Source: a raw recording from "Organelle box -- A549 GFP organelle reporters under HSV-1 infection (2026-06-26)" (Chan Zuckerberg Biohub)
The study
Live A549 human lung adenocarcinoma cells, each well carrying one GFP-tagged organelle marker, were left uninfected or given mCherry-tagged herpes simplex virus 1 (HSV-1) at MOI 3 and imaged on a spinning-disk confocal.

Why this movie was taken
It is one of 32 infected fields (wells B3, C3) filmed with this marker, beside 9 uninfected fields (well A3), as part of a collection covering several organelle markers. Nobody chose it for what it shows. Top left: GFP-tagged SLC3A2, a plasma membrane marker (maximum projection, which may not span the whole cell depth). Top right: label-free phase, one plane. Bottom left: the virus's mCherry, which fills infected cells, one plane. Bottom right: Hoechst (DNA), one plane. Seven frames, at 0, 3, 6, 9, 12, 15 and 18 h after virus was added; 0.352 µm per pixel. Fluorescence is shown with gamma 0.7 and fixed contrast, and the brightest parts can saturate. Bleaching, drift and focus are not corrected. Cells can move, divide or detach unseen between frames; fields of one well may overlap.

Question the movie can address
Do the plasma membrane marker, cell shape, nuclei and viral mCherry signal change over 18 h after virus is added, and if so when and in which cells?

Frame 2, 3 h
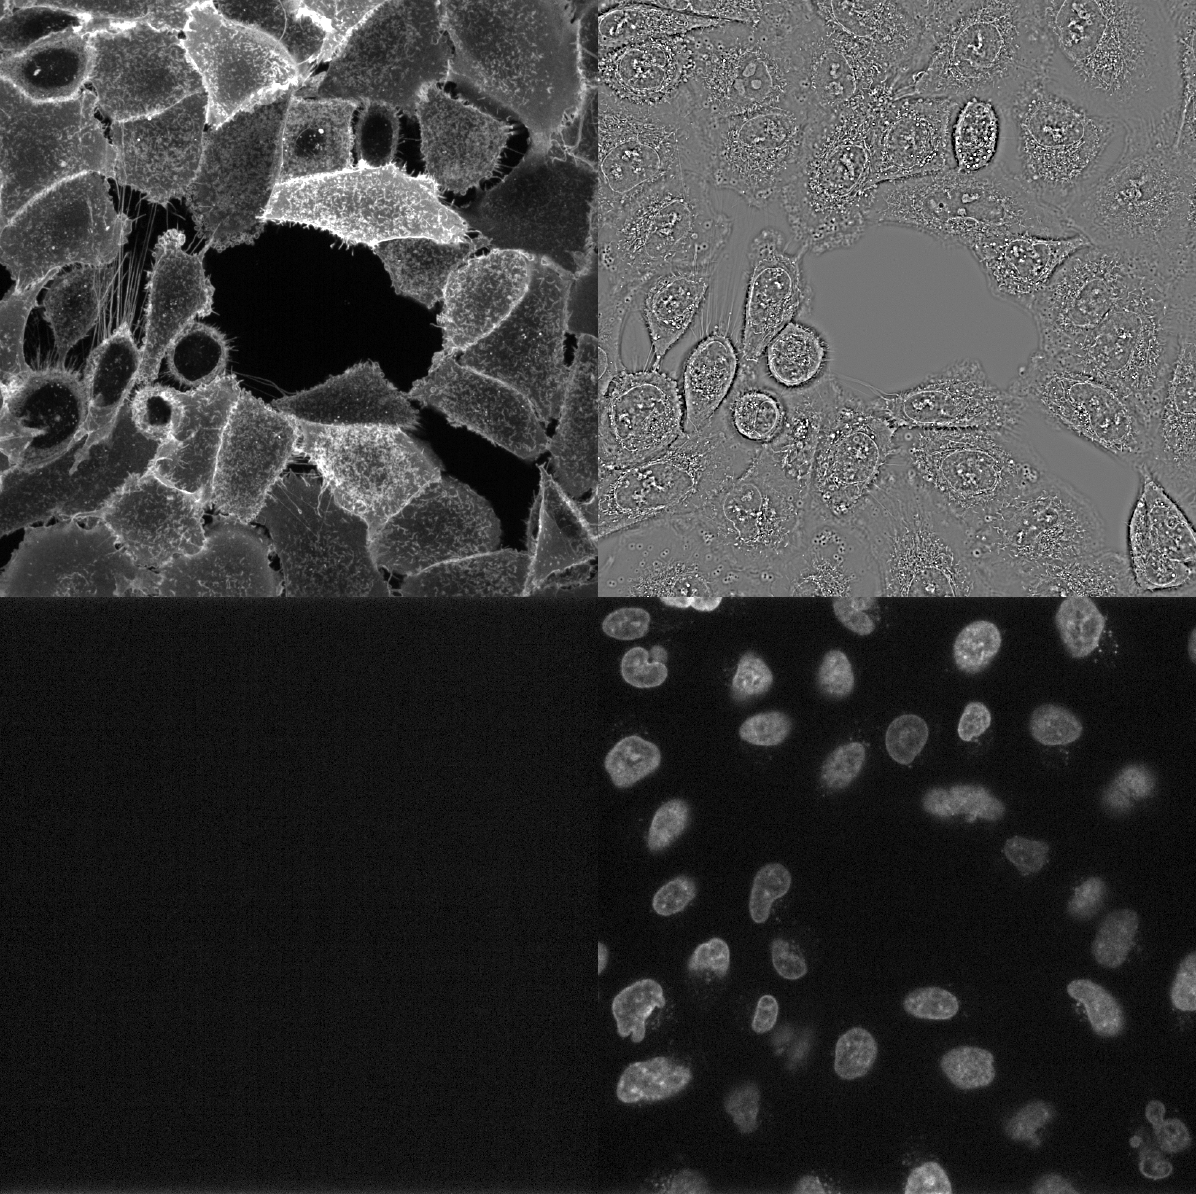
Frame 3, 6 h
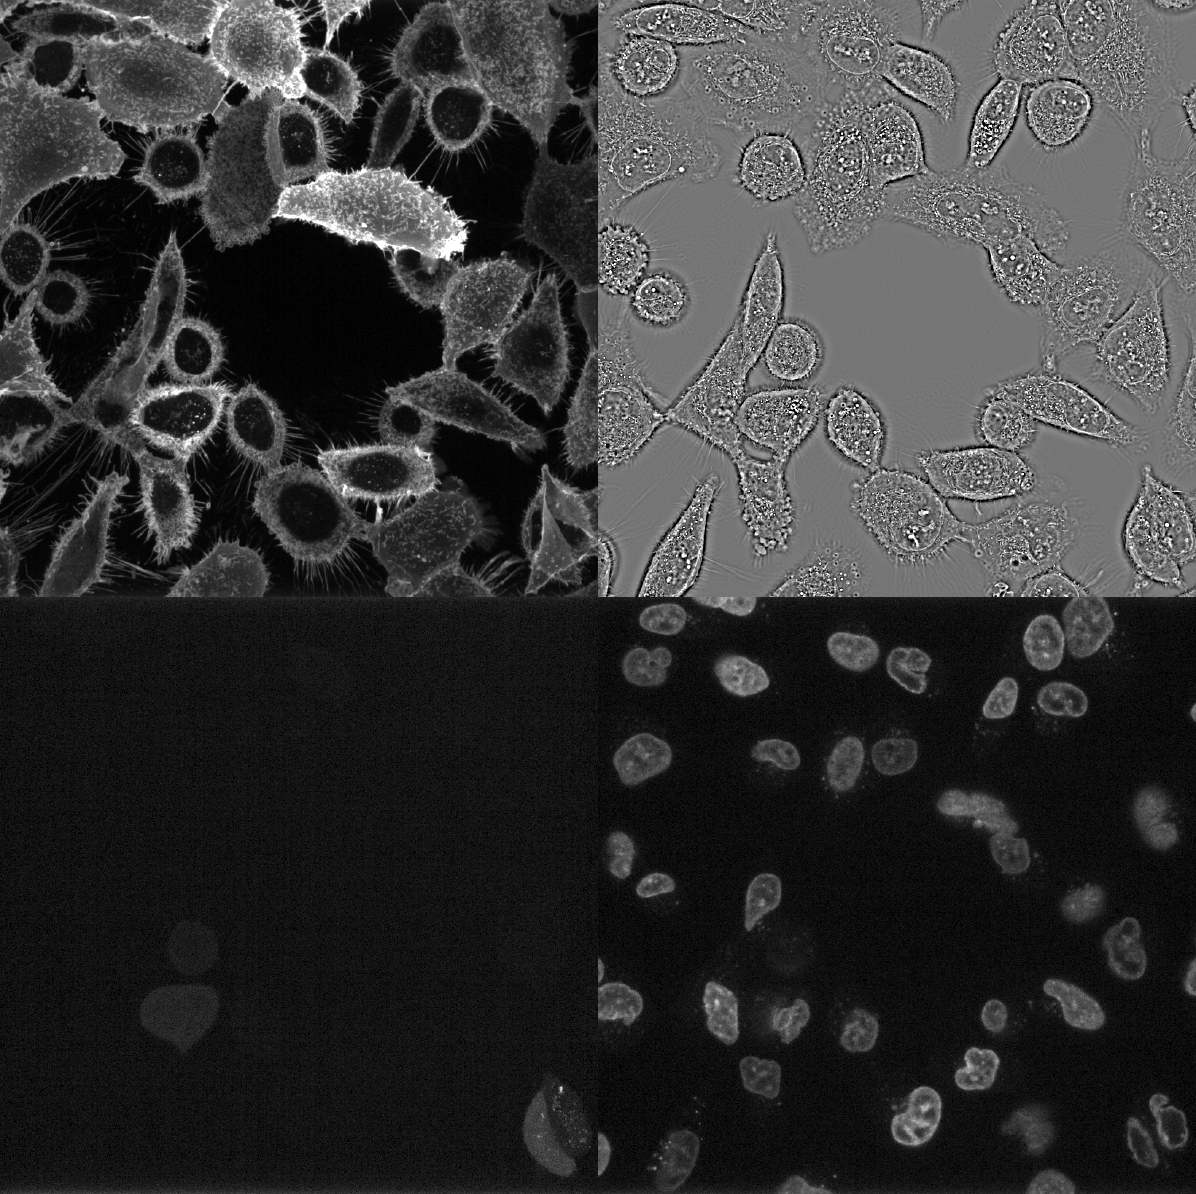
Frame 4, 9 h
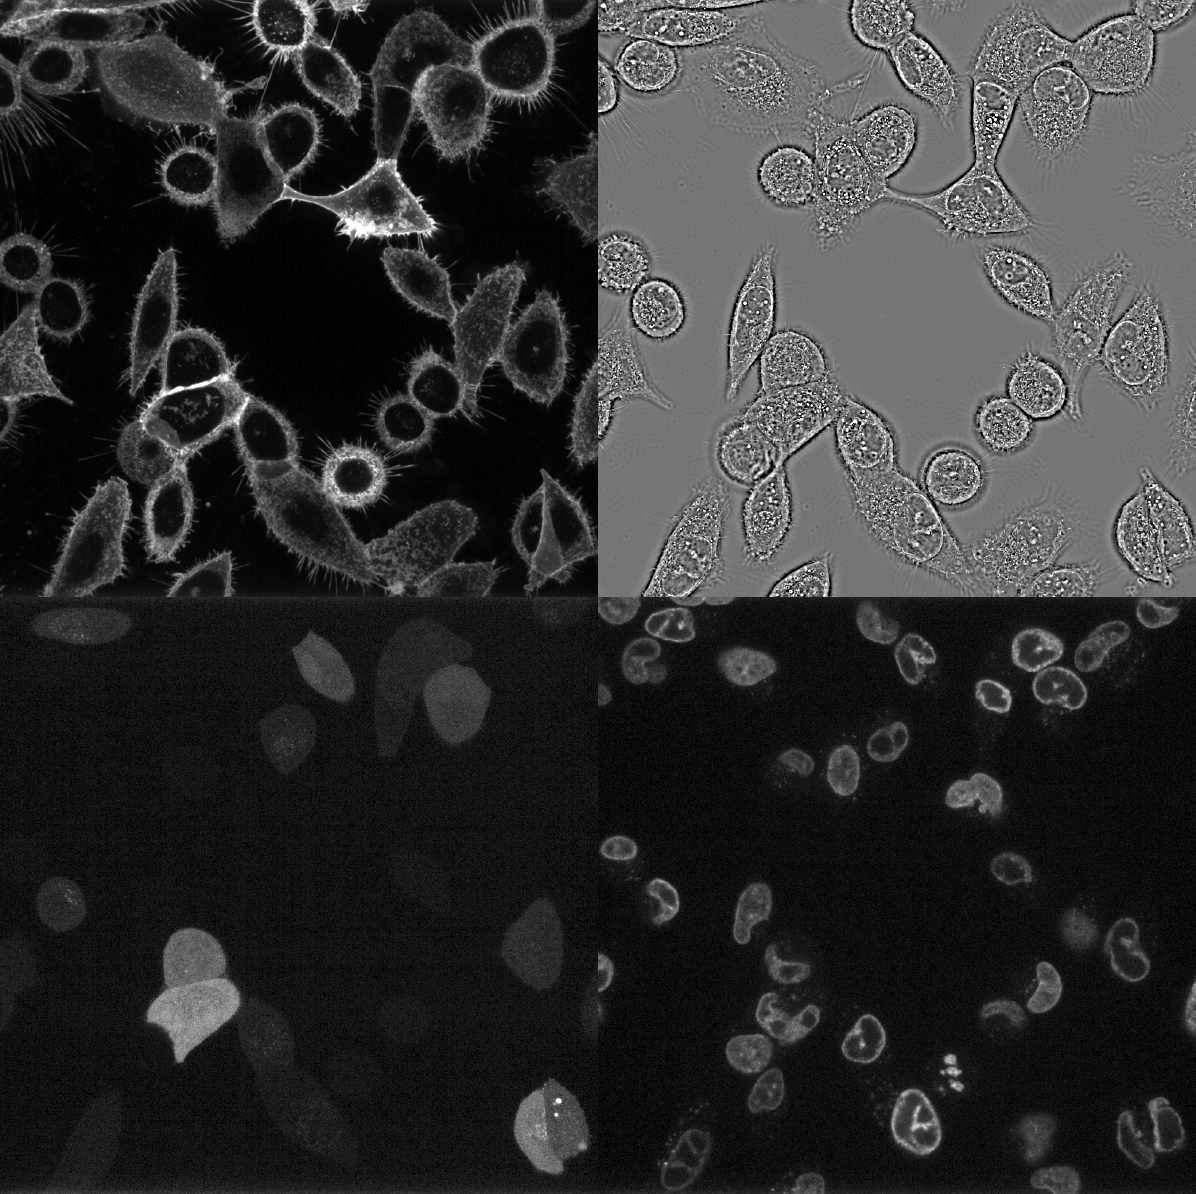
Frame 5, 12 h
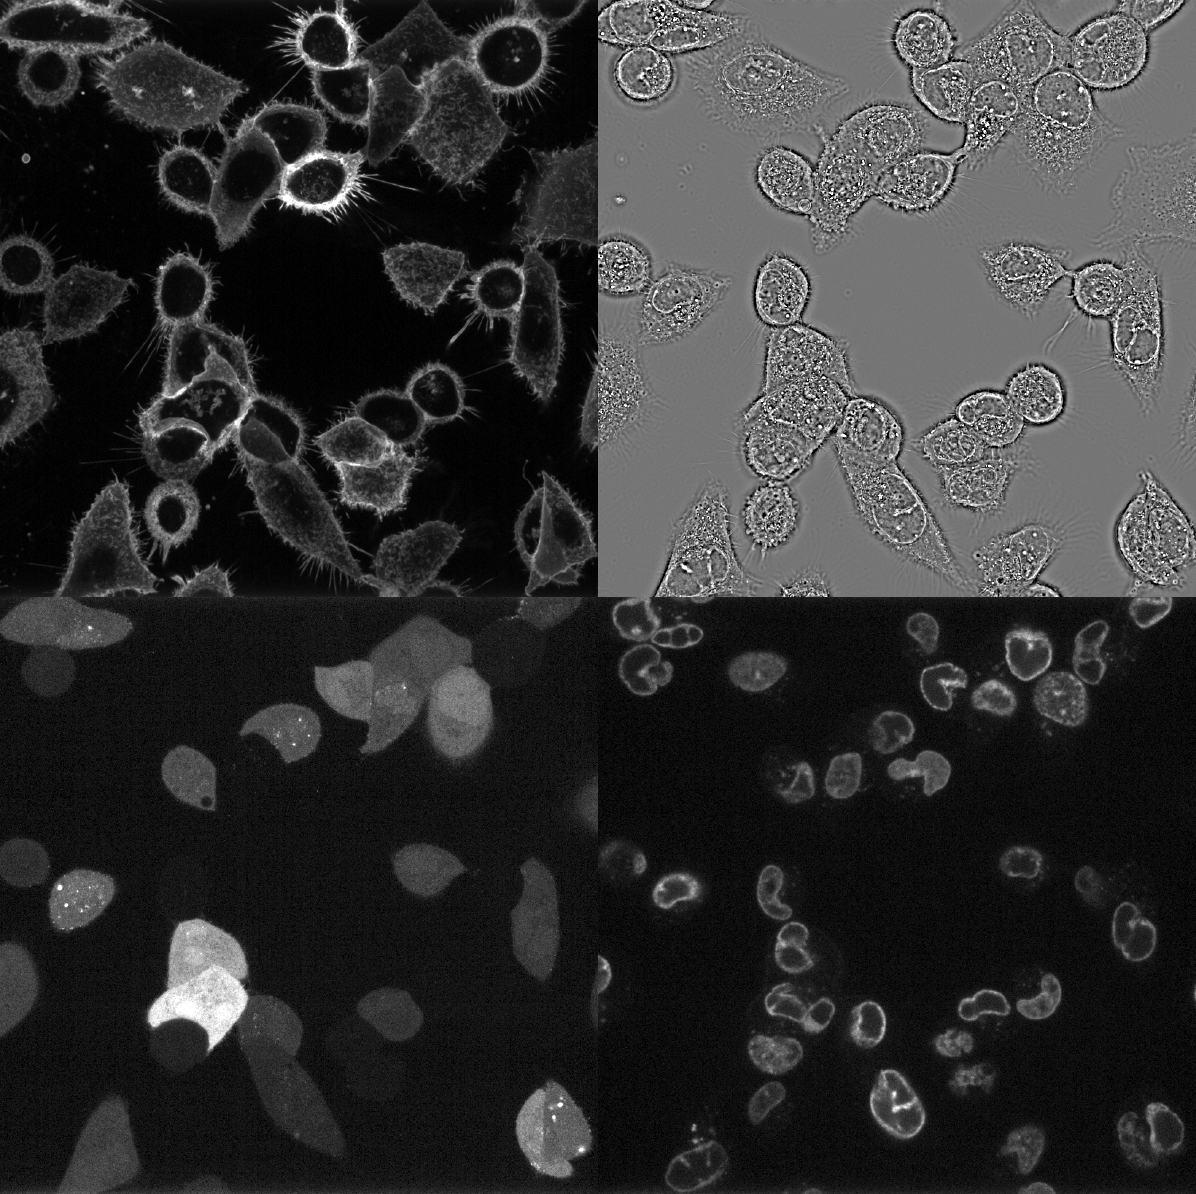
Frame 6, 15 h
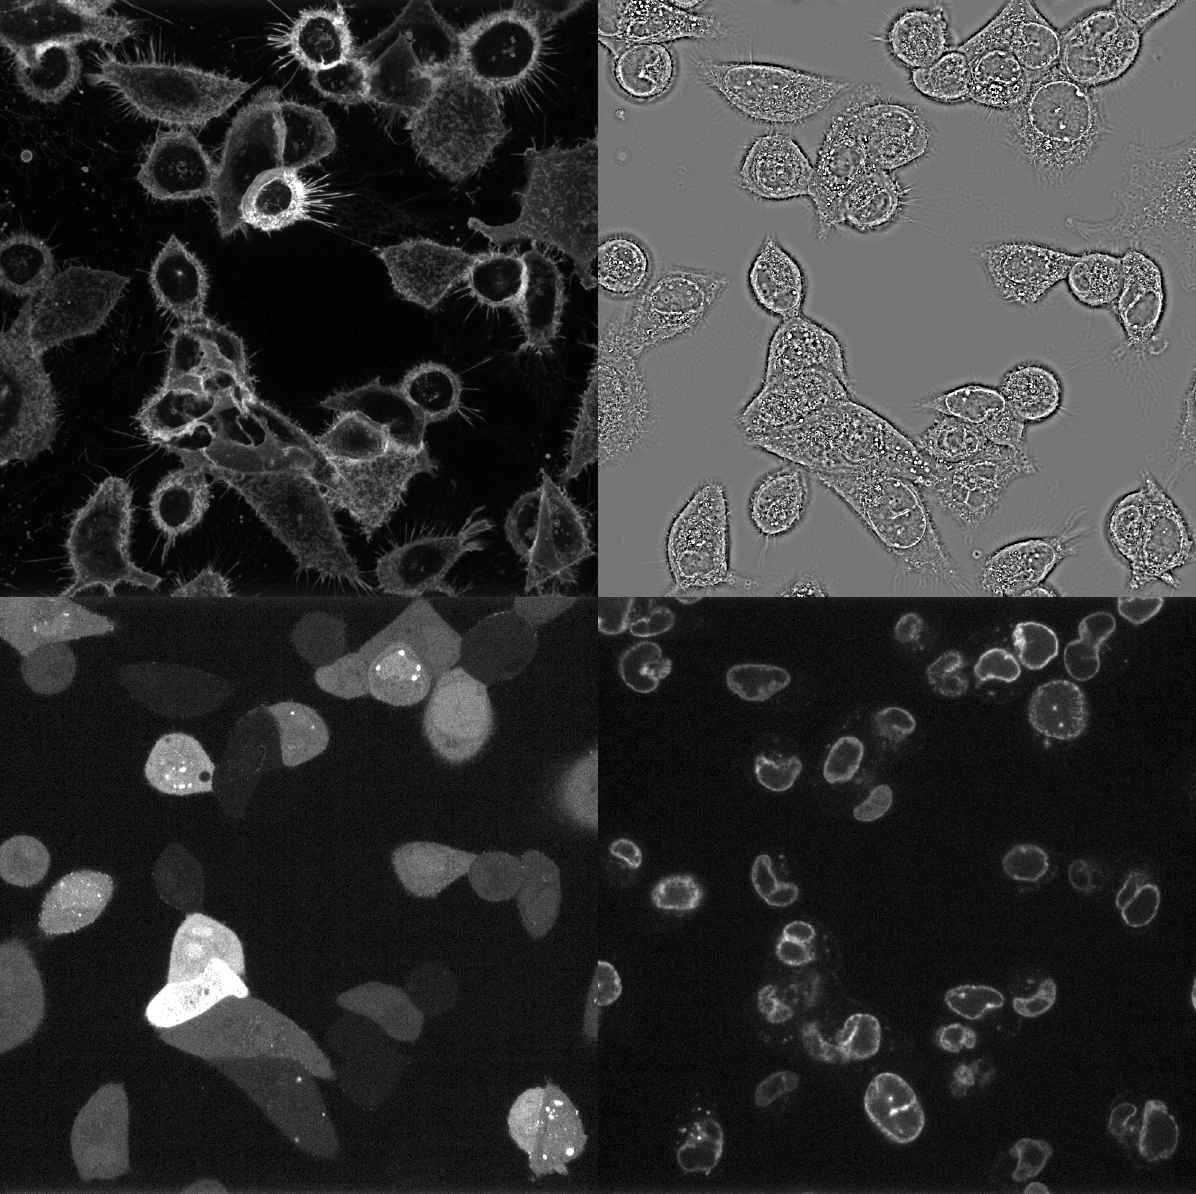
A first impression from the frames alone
Contraction precedes detectable viral mCherry and later partly reverses as mCherry rises. Seen: some cells have pulled in at 3 h with no detectable mCherry, and most cells around the gap have by 6 h, when only a few are weakly positive. From 12 h several positive cells flatten again, while some of the roundest cells stay near background. The notes report that two uninfected fields spread instead. Established: HSV-1 remodels actin and adhesions, and rounding is a usual cytopathic effect. Inference: rounding may be an early, transient state driven by entry signalling, immediate-early products or the inoculum, and re-spreading may need later viral or host activity. The order then would not be a simple march from healthy to rounded to dead. Reporter maturation and detection threshold could explain the lag but not the re-spreading.

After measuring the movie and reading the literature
Herpes-infected cells shrink early; a few spread again
Lung cells given herpes simplex virus usually pull in and round up hours before the virus's red reporter can be seen, and a small minority of the same cells later flatten again, but most do not and the field as a whole stays contracted.

First, the limits: no mock inoculum, inactivated virus or mutant was available, all uninfected fields come from one well, and the test tying re-spreading to reporter onset largely failed.

A549 cells given HSV-1 lose their spread shape early. Membrane-covered area in this field falls from 0.91 at 3 h to 0.75 at 6 h and 0.56 at 9 h with a stable count of nuclei, and single-plane phase agrees. The first cells, left of the gap, are round at 3 h with interphase nuclei and no red signal. At 6 h, 8 of 11 small segments are mCherry-negative. Among tracks in four infected fields that both contracted and turned positive, contraction came first in 28 of 39, with the reporter in 6, later in 5; using the 0 h area instead gives 18 of 27, and B3_9 then goes the other way, 1 to 3. Two uninfected fields spread. A fluorescent reporter takes time to accumulate and one plane favours thick cells, so this does not place contraction before viral gene expression.

Re-spreading is real but rare. Of 40 tracks that contracted, 14 passed an automatic regrowth test and 5 survive inspection; two more main cells, the left-gap cell and the spindle (18 h only), are clear by eye. The best, at upper right, goes 1257 to 377 to about 1000 µm² as mCherry rises from nil to 95. Nuclei and neighbours show these are the same cells, and phase shows the halo lost, so projection alone did not make it.

Against an ordered recovery: covered area ends at 0.49; cells right of the gap shrink or stay round as mCherry rises; regrowth does not follow final mCherry (rho -0.12); against shuffled onsets only the +3 h gain (x1.16 versus x1.02, p 0.003) stands out, not +6 h or later; and 4 of 4 small uninfected tracks pass the same automatic test. Persistently negative round cells number at most two of 24.

I conclude that contraction ahead of the visible reporter is an ordinary, probably viral, cytopathic effect, followed by labile shape in which a few infected cells re-flatten. Fluctuation is the leading account of most re-spreading. Vaccinia contraction with respreading is the nearest known case (PMC5425256); an HSV-1 study reports no volume oscillation (PMC6249643). Focal-adhesion-stabilising HSV-1 proteins are a possible, untested mechanism. I did not find re-spreading after contraction in HSV-1 infection in print.

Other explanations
1) Shape fluctuation plus regression to the mean. For: in main, cells small at 9 h grew (5 of 8 >1.4x, none shrank) while large ones shrank (3 of 7); shuffled onsets explain about half of the +6 h gain; regrowth also scored in uninfected tracks (4 of 4); spindle goes spindle-round-spindle; one C3_15 cell re-flattens then re-rounds. Against: the +3 h gain exceeds the shuffle (p 0.003), though onset detection in one plane may favour thick, round cells. About 55% for most re-spreading.
2) Fusion, overlap or clustering. For: bright pair merges with neighbours at 15-18 h; multinucleate C3_15 cell grows to about 2000 µm². Against: (457,117) and the left-gap cell re-flatten as single cells. Some cases, about 20%.
3) Inoculum, medium or handling. For: no mock inoculum documented, one uninfected well, onset within 3 h. Against: contraction spreads over 3-9 h and nearly all cells turn positive. About 20% for the contraction.
4) Reporter lag. Very likely contributes to contraction-first; cannot explain re-flattening.
5) Different cells moving in: rejected for the hand-checked main cells (nuclei and neighbours continuous), with 3 h gaps.
6) Mitotic rounding: not the main cause; nuclei at 3 h are interphase.

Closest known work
Nearest: PMC5425256 (opened, passages): vaccinia contracts HeLa and U-2 OS cells, maximal near 3 h 40 min, then infected cells respread; driven by F11 via RhoC-ROCK. Same: early contraction then respreading, live cell area. Differs: poxvirus, population-wide respreading. Left as new: an HSV-1 counterpart in a few A549 cells.
PMC6249643 (opened, passages): holo-tomography; VACV but not HSV made cell volume oscillate; HSV-1-GFP in HeLa at MOI 10 showed CPE from 8-10 h. Same: label-free shape of HSV-1-infected cells. Differs: volume not spread area, sparse HSV times, later CPE; its negative for HSV counts somewhat against the novel reading.
PMC5215335 (opened, Results and Discussion passages): HSV-1 pUL7-pUL51 stabilises focal adhesions; mutants round faster. Same: viral control of rounding. Differs: fixed cells, no recovery sequence.
PMC2794559 and PMC13431605: abstracts only, not opened; actin control by vaccinia F11 and HSV-1 US3.

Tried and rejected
Tests needed and not possible here: mock inoculum, UV-inactivated virus, mutants, faster imaging, adhesion labels. Tests run that failed the claim: net field recovery in main; regrowth versus final mCherry; shuffled reporter onset at +6, +9, +12 h; uninfected comparison of regrowth (only 4 tracks). Sign tests (p 0.049, 0.008) are superseded by the shuffle. Automatic count of 14 re-spreaders cut to 5 after image inspection. Isolated-cell-only test: n 3-4, uninformative. Small coverage rise in B3_4 (0.465 to 0.508) is within segmentation uncertainty. Registration: GFP and Hoechst shifts a few pixels; phase registration unstable and ignored. Projection/excerpting: GFP maximum projection may misjudge rounded-cell outlines, but single-plane phase shows the same contraction and re-flattening. Single-plane mCherry can delay detection in thin flat cells and favour thick round ones, so it could create part of the link between onset and smallest area. 'No mCherry at 3 h' is specific to this field: faint single cells are visible in B3_4 and C3_15. Bleaching could lower GFP area by threshold, but phase coverage agrees.

